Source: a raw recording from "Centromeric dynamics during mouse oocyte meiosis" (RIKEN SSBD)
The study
The collection holds confocal time-lapses of mouse oocytes in meiosis, on SUMO, PIAS ligases, Sgo2 and PP2A at centromeres, and on centromeric cohesion.

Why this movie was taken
It is one of several recordings of oocytes expressing mEGFP-PIAS1, either the normal form or, as here, PIAS1(dn), the dominant-negative C350S form of this SUMO ligase. It was not chosen for what it shows and may be uneventful. Left panel: fluorescence, a maximum projection of 10 planes 2.7 µm apart, so depth is lost; green is mEGFP-PIAS1(dn), magenta is H2B-mCherry (chromosomes). Right panel: transmitted light, middle plane only. The field is 30 µm (0.094 µm per pixel), so it may not hold the whole oocyte. 105 frames, about 9.46 min apart, cover 0 to 983.4 min; the stage at the first frame is not recorded. Ten frames are missing and black. Whole-field jumps are probably the microscope re-centring on the chromosomes. Images are smoothed, gamma 0.8, with one fixed contrast per channel; bleaching is uncorrected.

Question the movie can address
Where is mEGFP-PIAS1(dn) over time, and what do the chromosomes do in an oocyte expressing it?

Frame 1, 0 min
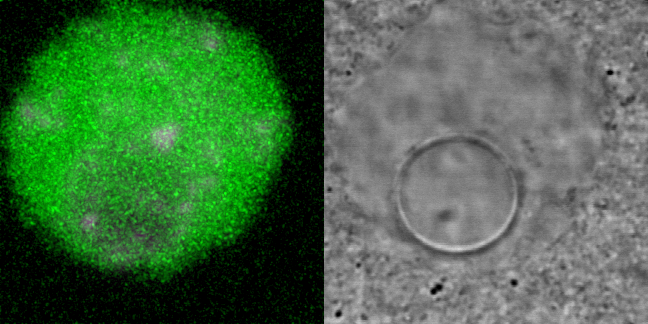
This is a fully grown-looking mouse oocyte held in prophase I, with its nucleus, the germinal vesicle, still intact. The nucleus is a smooth, clear region about 26 µm across within granular cytoplasm, and it contains one large nucleolus, the sharply rimmed sphere about 11 µm wide. mEGFP-PIAS1(dn) fills the nucleoplasm and is almost absent from the cytoplasm, so the mutant is still imported and retained. Its signal is weaker over the nucleolus, probably because that dense body excludes it, with protein above and below filling in the projection. H2B-mCherry marks a few faint chromatin patches, some close to the nucleolus; chromosomes are not yet individually condensed, and I see no clear enrichment of PIAS1(dn) on them.

Normally, rising CDK1 activity breaks down the nuclear envelope, chromosomes condense into bivalents, a spindle aligns them, and separase cleaves arm cohesin so that homologues part and a polar body forms. Sgo2-PP2A protects centromeric cohesin so sister chromatids stay together. PIAS1 is a SUMO E3 ligase; C350S is expected to disable its catalytic RING, so the mutant may compete with the endogenous enzyme. The movie asks where this protein goes once the envelope opens, and whether chromosomes condense, align and separate in its presence.

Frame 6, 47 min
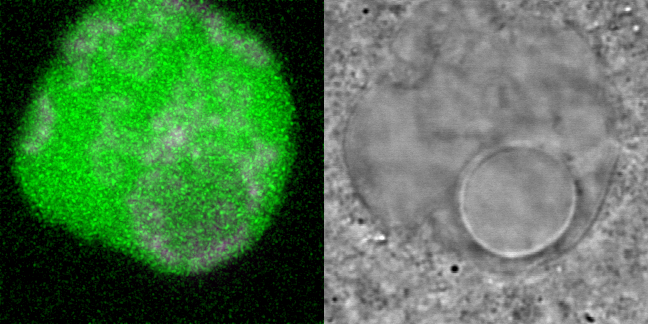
The oocyte is still in prophase I, but its nucleus appears to be preparing for breakdown. The envelope still acts as a barrier, because mEGFP-PIAS1(dn) stays in the nucleoplasm and stops sharply at the nuclear edge. Nuclear PIAS1(dn) looks somewhat brighter than at the start, perhaps through continued synthesis and import, though a shift in focal depth could contribute.

The nucleus loses its round outline, and by 38–47 min its boundary is lobed and indented. Similar ruffling often precedes envelope breakdown in mouse oocytes, when cytoskeletal forces act on a weakening lamina, but cytoplasmic forces can also deform an intact nucleus. H2B-mCherry marks broader, more distinct patches along the nuclear edge and around the nucleolus, suggesting early condensation; individual bivalents are not resolved. PIAS1(dn) shows no enrichment there.

The nucleolus remains intact at about 11 µm but shifts relative to the central chromatin patch, probably because the nucleus turns or its contents move.

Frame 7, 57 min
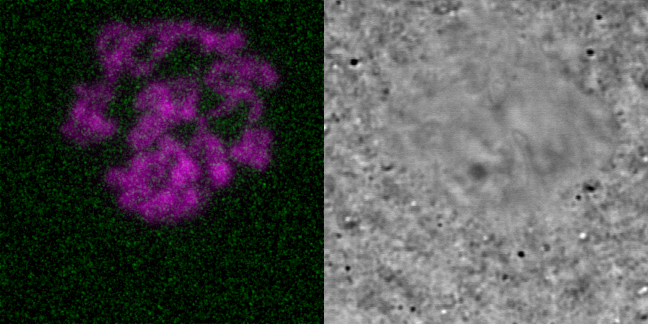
The oocyte has resumed meiosis: its germinal vesicle broke down within this single 9.5 min interval. mEGFP-PIAS1(dn) has lost its sharp nuclear boundary and is now faint across the field, with the former cytoplasm about twice as bright on display as before. A weak haze, locally about 1.6 times the surroundings, still lingers over part of the former nucleus, so the protein is probably caught late in spreading out. Release into the much larger cytoplasm should dilute a nuclear protein many-fold, so dispersal can explain the drop without degradation. The haze does not follow the chromatin, so I see no chromosomal enrichment, though a small bound pool could hide in the noise.

The nuclear rim and large nucleolus have also disappeared, consistent with CDK1-driven disassembly. A granule-poor zone remains, so organelles have not yet filled the former nuclear space.

H2B-mCherry now marks clumped, compacting chromatin, still scattered through that space and not resolved into bivalents; losing the overlapping PIAS1(dn) signal also makes it clearer. One cluster surrounds a dimmer centre, probably perinucleolar chromatin left as the nucleolus dissolved. The earlier ruffling therefore did precede breakdown.

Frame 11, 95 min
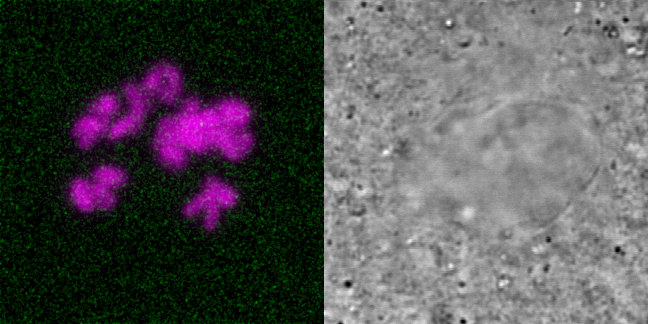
The oocyte is in early prometaphase I: its chromatin is compacting into individual bodies that start to rearrange. H2B-mCherry goes from diffuse clumps to denser, better-outlined bodies. By 95 min several have the ring, V-shaped or branched outlines expected of bivalents, though overlap prevents a count. Condensin activity under high CDK1 probably drives this, so PIAS1(dn) has not blocked condensation.

The chromosome set also draws in, from about 20 to 16 µm across by 85 min, when most of the chromatin still forms one connected mesh. By 95 min that mesh has parted into about four groups, the largest holding a little under half of the H2B signal. That quick regrouping suggests new microtubules are moving chromosomes, although the spindle is unlabelled and rotation could contribute. No metaphase plate has formed.

Around the chromosomes, the granule-poor zone becomes a smoother oval with a partial rim, probably organelles or membranes bordering the nascent spindle region. A 2–3 µm sphere at its edge at 76–85 min may be a nucleolar remnant or a vesicle.

mEGFP-PIAS1(dn) loses its last nuclear haze by 66 min and stays faint and dispersed, without clear centromere-like foci.

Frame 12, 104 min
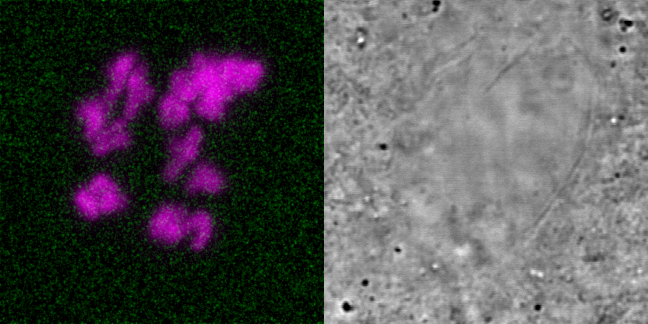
The oocyte is still in early prometaphase I, and its chromosomes spread apart instead of continuing to gather. H2B-mCherry now extends about 18–19 µm, up from roughly 16–17 µm. The large cluster persists, but more separate bodies lie beyond it, including rod-like ones about 5 µm long with gaps between them. These are probably single bivalents, though they cannot be counted or matched confidently with the previous frame.

In other mouse oocytes, a growing microtubule mass pushes bivalents outward before they align, which could explain this loosening. With the spindle unlabelled, a turn of the whole set could also spread its projection. The earlier inward movement was therefore not the start of steady alignment, and no plate is visible.

The granule-poor zone also enlarges, with a longer curved border and fine lines nearby, probably membrane sheets around the spindle region. mEGFP-PIAS1(dn) remains dispersed, with no clear chromosomal or centromere-like enrichment.

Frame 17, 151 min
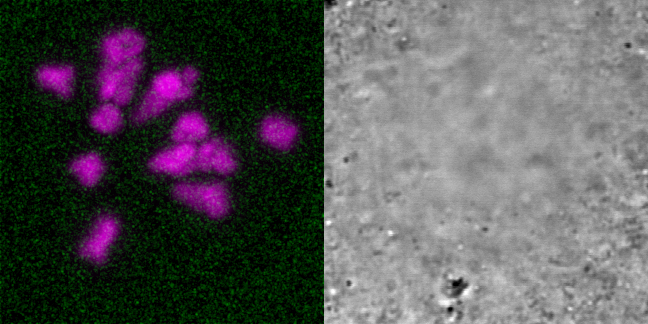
The oocyte is still in prometaphase I, and its bivalents are now being driven widely apart, with a partial regathering at the end. H2B-mCherry widens from about 18–19 µm to at least 27–28 µm by 123–132 min. The dense cluster breaks up into discrete bodies. Because the set expands in both in-plane directions, rotation alone is unlikely, which strengthens the idea of outward pushing by a growing microtubule mass, still unlabelled. In other mouse oocytes, chromosomes move over the surface of a ball-shaped early spindle to its rim, the prometaphase belt (PMC12457643).

By 151 min the long axis has shortened to about 24 µm, with several bodies grouped centrally but others isolated. Most look stouter than the rods at 104 min, consistent with continued condensation. Some taper, perhaps from pulling at centromeres or from tilt. There is no plate or belt, roughly 95 min after envelope breakdown. Companion oocytes expressing normal PIAS1 are scattered just as widely at this stage, so this is not a sign of the mutant.

The curved membrane-like border has disappeared from this plane, and the granule-poor zone is broader and less defined. mEGFP-PIAS1(dn) stays dispersed, without clear centromere-like foci.

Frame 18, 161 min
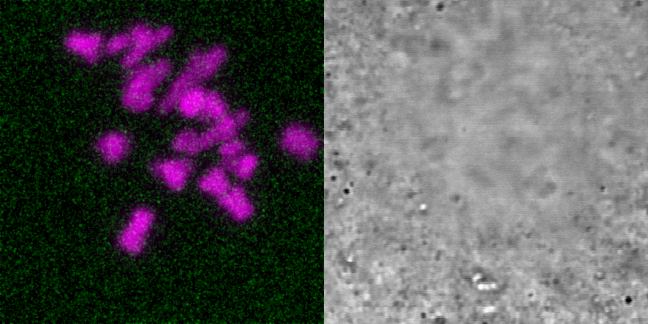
The oocyte stays in prometaphase I, and its bivalents are rearranging locally without moving toward a plate. The H2B-mCherry-marked set keeps its overall span of about 24 µm, and the most isolated bivalents hold roughly the same arrangement, shifting only about 1–2 µm relative to one another once the common displacement is set aside. The main change is among the inner bivalents: the compact central group opens into a loose, oblique chain of smaller, better-separated bodies. The regathering noted at 151 min therefore did not continue.

Individual bivalents are probably being moved and turned by early, unstable microtubule contacts, though spindle and kinetochores are unlabelled. Several bodies look slimmer or two-lobed, including a pair about 5 µm long that could be one bivalent seen side-on or two neighbours touching. Reorientation in depth could also reveal them. The chain is not yet a convincing belt.

mEGFP-PIAS1(dn) remains faint and dispersed, with no clear chromosomal foci.

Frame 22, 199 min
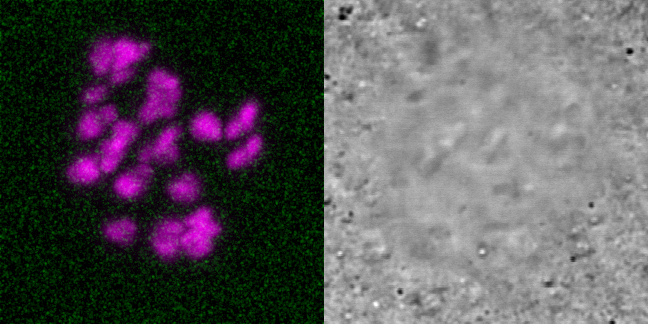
The oocyte remains in prometaphase I, drawing in its outlying bivalents without building a plate. The H2B-mCherry-marked set narrows from about 23–24 to 18–19 µm in one direction by 180 min but stays about 21 µm long. Two isolated bivalents seem to join the main group, which becomes an oblique band, though one might instead have moved in depth. By 199 min the band has loosened into a broad array with clear gaps, so it was transient.

Several elongated bivalents now tilt the same way. They may be stretching along a developing spindle axis, as homologous kinetochores attach to opposite poles; with both unlabelled, this is a guess. Rotation of the set could also explain part of the band's opening. A rounder granule-poor zone, about 20 µm across, surrounds the chromosomes, consistent with an enlarged spindle region excluding organelles.

At about 140 min after envelope breakdown, incomplete alignment is not clearly abnormal for mouse oocytes. mEGFP-PIAS1(dn) stays dispersed, without clear chromosomal foci.

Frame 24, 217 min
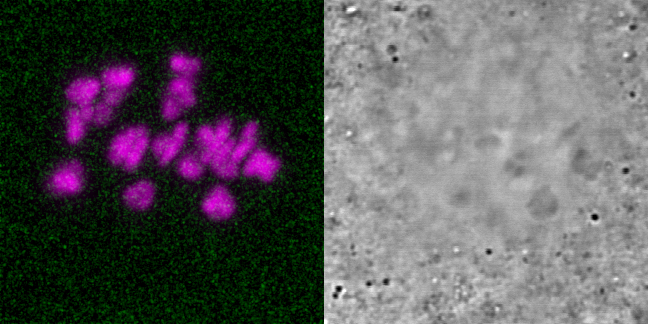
The oocyte is still in prometaphase I, but its bivalents are now rearranging in a more directed way, closing up along one direction and spreading across it. The H2B-mCherry-marked set shortens from about 21 to 19 to 16 µm along its former long axis, while it widens from about 18 to 20 to 22 µm. By 217 min several inner bivalents form a loose row, with crowded or overlapping bodies at one end. Others remain well to either side, so this is not a plate.

Several slender bivalents lie steeply across this row, extending the shared tilt seen at 199 min. That is what early congression on a spindle becoming bipolar would produce, with homologues pulled toward opposite poles, but spindle and kinetochores are unlabelled. Rotation of a three-dimensional array could also change both spans, so the trend must persist to be convincing.

The granule-poor zone still surrounds the chromosomes, and mEGFP-PIAS1(dn) remains faint and dispersed, without clear centromere-like foci.

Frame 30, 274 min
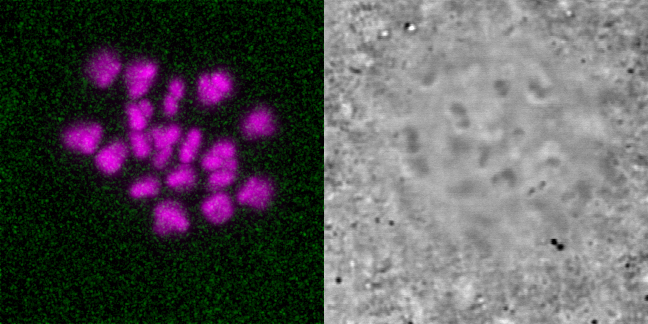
The oocyte is still in prometaphase I: its bivalents line up in a shared direction, but no lasting plate forms. Between 227 and 246 min many slender, two-lobed, H2B-mCherry-marked bivalents lie nearly parallel in oblique rows. That strengthens the reading from 199 min that homologues are being pulled toward opposite sides of a spindle becoming bipolar, though spindle and kinetochores remain unlabelled.

From 255 min the rows loosen, and by 274 min the set is a rounder array of about 20 by 17 µm with clear gaps. The closing-up seen at 217 min therefore did not persist. The slender bivalents also stand more steeply, so the spindle has probably turned, and tilting of the array could explain part of this opening.

Roughly 18–20 bodies can now be told apart, close to the 20 bivalents of a mouse oocyte, so homologues appear still joined. mEGFP-PIAS1(dn) remains dispersed. About 220 min after envelope breakdown, incomplete alignment is not clearly abnormal.

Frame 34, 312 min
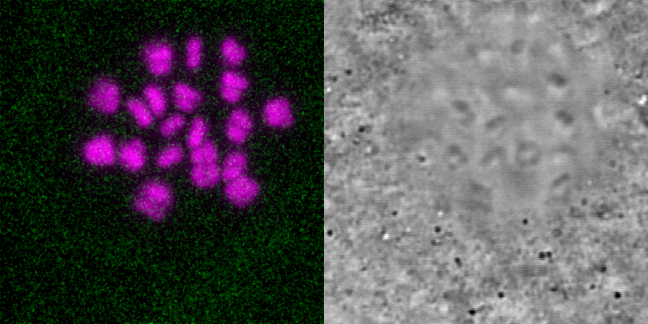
The oocyte still holds its homologues together, and its bivalents are now settling into a fairly stable arrangement instead of being swept around. I can distinguish 20 H2B-mCherry-marked bodies at 312 min, matching the expected number of intact bivalents. The array stays about 20 by 17 µm, and most outer bivalents keep their places. Inner ones mainly turn and shift locally, while two overlapping bodies at one edge separate.

The slender inner bivalents no longer share one tilt, weakening the earlier case for an in-plane spindle axis. Larger, rounder bodies lie mostly outside and smaller ones inside, a layout typical of a plate seen from a spindle pole. Several bivalents across the array also appear together in the middle transmitted-light plane. The spindle may therefore have turned toward the viewer, so my earlier "no plate" statements were too firm. A loose prometaphase array remains possible, because the projection hides depth.

mEGFP-PIAS1(dn) stays dispersed, without clear chromosomal foci.

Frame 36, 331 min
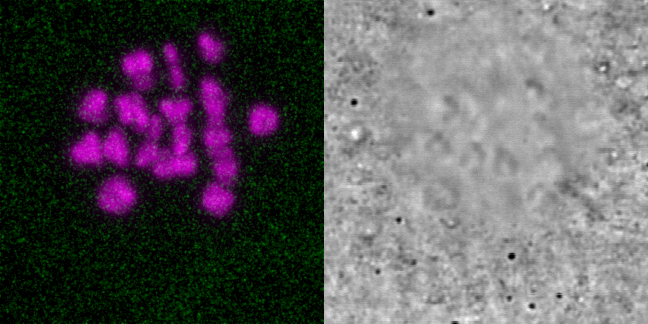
The oocyte is still holding its homologues together, with a stable overall arrangement in which mainly the inner bivalents turn and crowd. The H2B-mCherry-marked set keeps its roughly 20 by 17 µm span, and most outer bivalents remain recognisable in place. Two slender inner bivalents come together by 321 min. By 331 min several others overlap, including a column along one side, so all 20 can no longer be separated.

One slender outer bivalent lengthens from about 3 to just over 4 µm, with two lobes joined by a narrow waist. A neighbouring stout one shows a dimmer lobe displaced in a similar direction. A modest tilt away from the suggested pole-on view could expose the homologues like this with little change in span; stretching between opposite poles could add to it. Without spindle or depth information, a loose prometaphase array remains possible.

No two sets move apart, so I see no anaphase about 275 min after envelope breakdown. mEGFP-PIAS1(dn) stays dispersed, without clear chromosomal foci.

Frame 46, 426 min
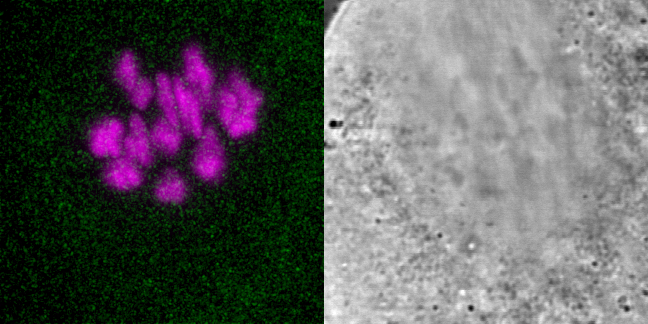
The oocyte now shows signs of an organised bipolar spindle, and its bivalents draw closer together while homologues stay joined. The H2B-mCherry-marked set keeps its size until 359 min, shrinks from about 19 by 16 µm to 15–16 µm across by 397 min, then holds. Because both in-plane spans shorten, turning about a single axis is unlikely to explain it all; congression probably contributes.

Slender inner bivalents again lie parallel at 378 min and from 407 min, some reaching about 5 µm. By 407–426 min the granule-poor zone is elongated and streaked along nearly the same direction, probably by spindle fibres. Homologues are therefore probably pulled toward opposite poles, although tilting away from the pole-on view also exposes bivalent length.

The oocyte's edge appears at 426 min, about 18 µm from the chromosomes, which may reflect spindle migration or a change in focal plane. About 370 min after envelope breakdown, there is no anaphase, and mEGFP-PIAS1(dn) remains dispersed.

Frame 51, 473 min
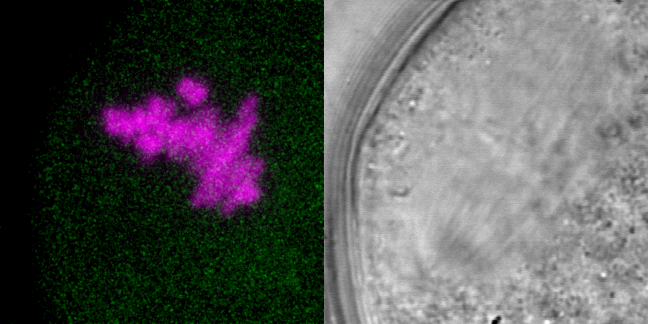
The oocyte appears to hold its bivalents in a metaphase I-like plate, now seen closer to side-on. By 444 min the H2B-mCherry-marked set is a band about 16 µm long but only 10 µm deep, with slender bivalents standing across it. Unchanged length with reduced depth suggests mainly rotation, strengthening the pole-on plate reading from 312 min. The band opens to about 13 µm at 454–463 min, then narrows again by 473 min, especially in its cortex-facing half.

The bivalents turn together with streaks in the granule-poor zone, which are probably spindle fibres; their matching direction supports bipolar tension. One rounded body stays beside the band from 454 min: perhaps a misaligned bivalent, or one at another depth.

Chromosomes lie about 13 µm from the cortex by 444 min, versus 18 µm, so the spindle may have migrated, unless the optical plane changed. Its inferred axis runs roughly along the nearby cortex. No anaphase is visible. mEGFP-PIAS1(dn) remains in the cytoplasm, above the darker exterior, without chromosomal foci.

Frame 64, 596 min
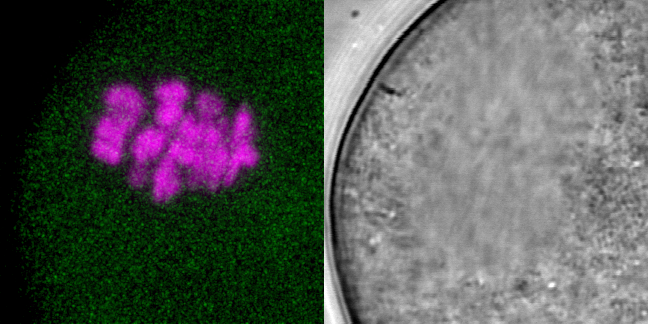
The oocyte keeps its homologues joined at metaphase I, with the plate at its clearest in this interval before the spindle appears to turn. At 492 min slender, H2B-mCherry-marked bivalents stand parallel across an oblique band; the rounded body that lay apart at 473 min is no longer isolated, so it has either joined the plate or moved in depth. At 520 min the band is its narrowest, about 16 µm long and only 9 µm deep, close to one stretched bivalent's length, as a well-aligned plate seen side-on would be.

By 558 min the set is a broader array, about 15 by 13 µm, and many bivalents stand more steeply. The granule-poor zone becomes elongated in much the same direction. This shared change favours spindle rotation and tilting over loss of alignment, although some loosening is possible.

By 596 min the array is about 11–12 µm deep, with no separating sets about 540 min after envelope breakdown. Two companion oocytes with the same mutant began anaphase about 7–7.5 h after breakdown, so this one is already later. The chromosomes come no nearer the cortex.

Cytoplasmic mEGFP-PIAS1(dn) rises steadily, about 1.5-fold over the interval, probably through continued translation, without chromosomal foci.

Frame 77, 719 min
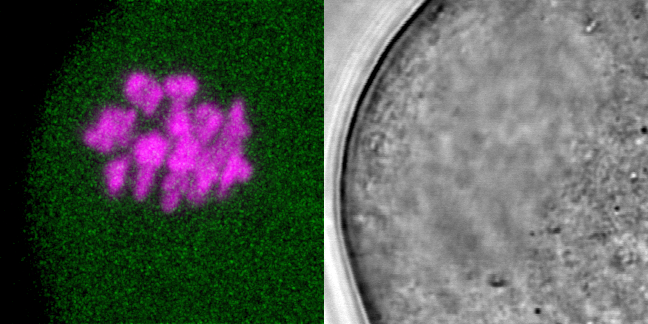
The oocyte remains at metaphase I, its homologues still joined about 665 min after envelope breakdown, with no sustained anaphase-like separation. The H2B-mCherry-marked array stays about 15 µm long, while its depth fluctuates between 11 and 14 µm. Slender bivalents persist roughly across the band, and stouter ones on the cortex-facing side shift and turn. One body projects poleward by 634–662 min but keeps a narrow connection to the chromatin beneath, then draws closer at 681 min. It could be a stretched bivalent or overlapping neighbours; either way, no homologue clearly escapes.

Persistent spindle forces with intact cohesin could explain this motion without division, though tilting also contributes. Five companion oocytes, two with this mutant and three with normal PIAS1, began anaphase I about 7–10 h after breakdown, so this one is now later than all of them. Since others carrying the mutant divided, PIAS1(dn) alone does not impose this block; the checkpoint may still restrain the APC/C here, for an unknown reason.

The array comes no closer to the cortex in any sustained way. mEGFP-PIAS1(dn) climbs about another 1.5-fold in the cytoplasm, probably from continued translation, and is never brighter on the chromosomes than around them.

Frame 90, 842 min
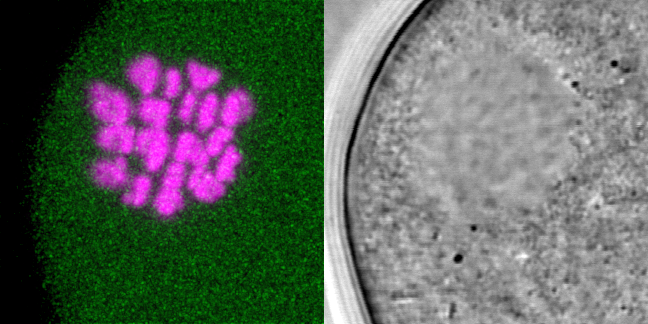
The oocyte is still arrested with its homologues joined, about 790 min after envelope breakdown, and its spindle has probably turned back toward a pole-on view. The H2B-mCherry-marked array keeps its 15–16 µm length but deepens from about 13 to 15 µm. Mainly from 775 min, its crowded half opens into separate bivalents. Meanwhile the granule-poor zone changes from a long oblique region to a compact, nearly round one about 15 µm across, as a spindle seen toward its end would. Loosening of the plate could contribute, since the projection hides depth.

About 18–20 bodies are distinguishable, close to the full set of intact bivalents, so cohesin has not visibly failed. Stout bodies on the cortex-facing side show dim centres at 775–804 min, probably ring bivalents joined by two chiasmata.

No polar body appears in the field, and the array stays about equally far from the cortex. The anaphase delay deepens, though its cause remains unresolved. mEGFP-PIAS1(dn) keeps accumulating in the cytoplasm, by roughly a quarter over the interval, while H2B-mCherry on the chromosomes also brightens, so translation of both injected messages probably continues. PIAS1(dn) is slightly weaker over the chromosomes than around them, without foci.

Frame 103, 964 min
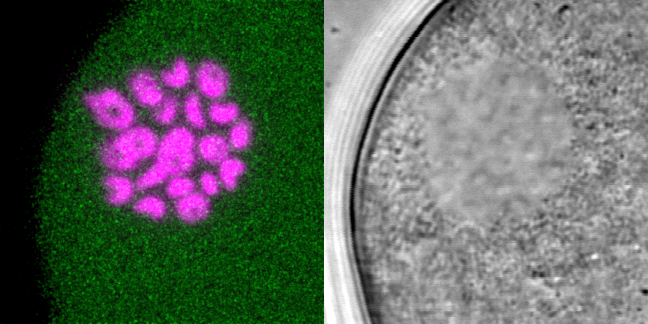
The oocyte is still arrested at metaphase I about 910 min after envelope breakdown, its homologues joined and its spindle now probably seen almost pole-on. The H2B-mCherry-marked array stays 15–16 µm across, while crowded, slender bivalents give way by 879 min to rounder, better-separated bodies. The granule-poor zone also becomes rounder and more sharply bounded, which favours tilting over loosening of the plate, though a spindle that has shortened and rounded up would look similar.

Most bivalents then keep their neighbours. Two stout ones on the cortex-facing side come together by 927 min and still overlap at 964 min. Several show persistent dim centres, strengthening the ring-bivalent reading; probably chromosome arms loop out in the plate between two chiasmata. About 20 bodies remain distinguishable despite overlap, so arm cohesion appears intact.

There is no anaphase or visible polar body, and no sustained approach to the cortex. Persistent checkpoint restraint of APC/C could explain this, but the cause remains untested. The long rise of cytoplasmic mEGFP-PIAS1(dn) levels off after about 920 min, as if synthesis and loss now balance. Even at this high level the mutant shows no chromosomal foci, and stays slightly weaker over the chromosomes.

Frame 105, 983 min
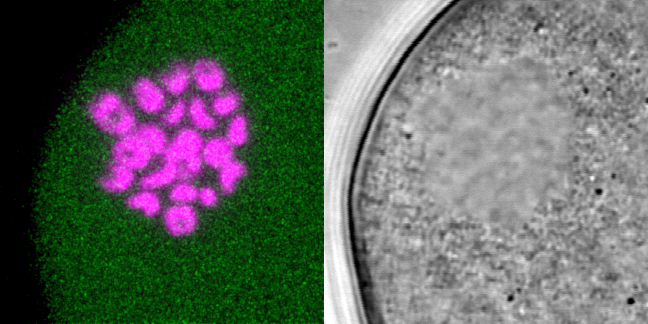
The oocyte ends the recording still arrested at metaphase I, about 930 min after envelope breakdown, with its homologues apparently joined. Nearly every H2B-mCherry-marked bivalent keeps its neighbours, and about 19–20 bodies can be told apart, allowing for overlap in the centre. The granule-poor zone stays nearly round, so the spindle is probably still seen close to pole-on.

Movement is local: by 983 min the array lengthens by about 1 µm as a ring-like bivalent at its margin shifts outward, while the large cortex-facing ring turns or stretches and meets the stout pair beside it. Small kinetochore pulls or slight tilting could both do this. Dim centres persist in several bivalents, supporting the ring reading.

No polar body is visible in this limited field. mEGFP-PIAS1(dn) stays dispersed through the cytoplasm without chromosomal foci. Companion oocytes expressing normal PIAS1 do gather it on chromosomes, in bright foci around or after anaphase I, so the mutant differs in where it goes. Chromosomes condensed and probably aligned here but never separated. Two companion oocytes with the same mutant did divide, so the mutant alone cannot explain this arrest.

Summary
A mouse oocyte leaves prophase I when CDK1 activity dismantles its nucleus; microtubules then align homologue pairs until APC/C activates separase. Here the nucleus held mEGFP-PIAS1(dn) until 47 min and broke down by 57 min, releasing the protein into the cytoplasm. Chromatin condensed into discrete bodies by about 95 min. Bivalents spread across at least 27–28 µm at 123–132 min, probably pushed by growing microtubules, then regathered. About 20 bodies were distinguishable at 312 min, matching the full set of joined bivalents, possibly in a loose plate seen pole-on. The set tightened to 15–16 µm by 397 min. From 444 min bivalents stood across a band, narrowest at 520 min (about 16 by 9 µm), which supports a bipolar spindle although the spindle is unlabelled. Afterwards the array repeatedly turned or loosened, probably returning to a pole-on view by 842–964 min. Homologues remained apparently joined at 983 min, about 930 min after nuclear breakdown, with no anaphase or polar body seen. Cytoplasmic PIAS1(dn) meanwhile rose roughly fourfold, mostly between 450 and 920 min.

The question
The movie largely answers this. PIAS1(dn) is nuclear at 0–47 min, then dispersed from 57 min, accumulating steadily in the cytoplasm until about 920 min. It is never clearly enriched on chromosomes and ends slightly weaker over them than around them, though a small bound pool could be hidden by noise. In three companion oocytes normal PIAS1 does gather on chromosomes, so the C350S form seems to have lost this behaviour. Chromosomes clearly condense (95–151 min) and remain as about 20 bodies (312, 983 min). Alignment is probable, best supported at 520 min, but the projection hides depth. The failure to divide is not a general effect of the mutant: two companion oocytes with it began anaphase I about 7–7.5 h after nuclear breakdown, and three with normal PIAS1 at about 7–10 h.

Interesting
1. This oocyte alone, of the six compared, never separated its homologues. The checkpoint may still be restraining APC/C, separase may be unable to cut cohesin, or the spindle may be incompletely bipolar; reduced KIF11 delays or blocks anaphase this way in other mouse oocytes (PMC12457643). I am confident of non-separation, not of its cause. Imaging securin and cyclin B1, adding an Mps1 inhibitor, and scoring many oocytes per group would test this.

2. Normal PIAS1 forms bright chromosomal foci around or after anaphase I, but PIAS1(dn) does not, even in the two mutant oocytes that divided. Ligase activity may be needed to hold PIAS1 on chromosomes, or the mutation may disturb binding directly. The difference is clear; the mechanism is a guess. Photobleaching recovery of both forms, and acute SUMO inhibition in oocytes with normal PIAS1, would test it.

3. The array and granule-poor zone turned together (444–596 and 775–964 min) without sustained approach to the cortex after 444 min. The spindle may be poorly anchored, perhaps through altered actin forces. Turning is likely; an anchoring defect is speculative, and late rounding of the spindle is not excluded. Three-dimensional tracking of spindle poles and F-actin in whole oocytes would separate rotation from plate loosening.

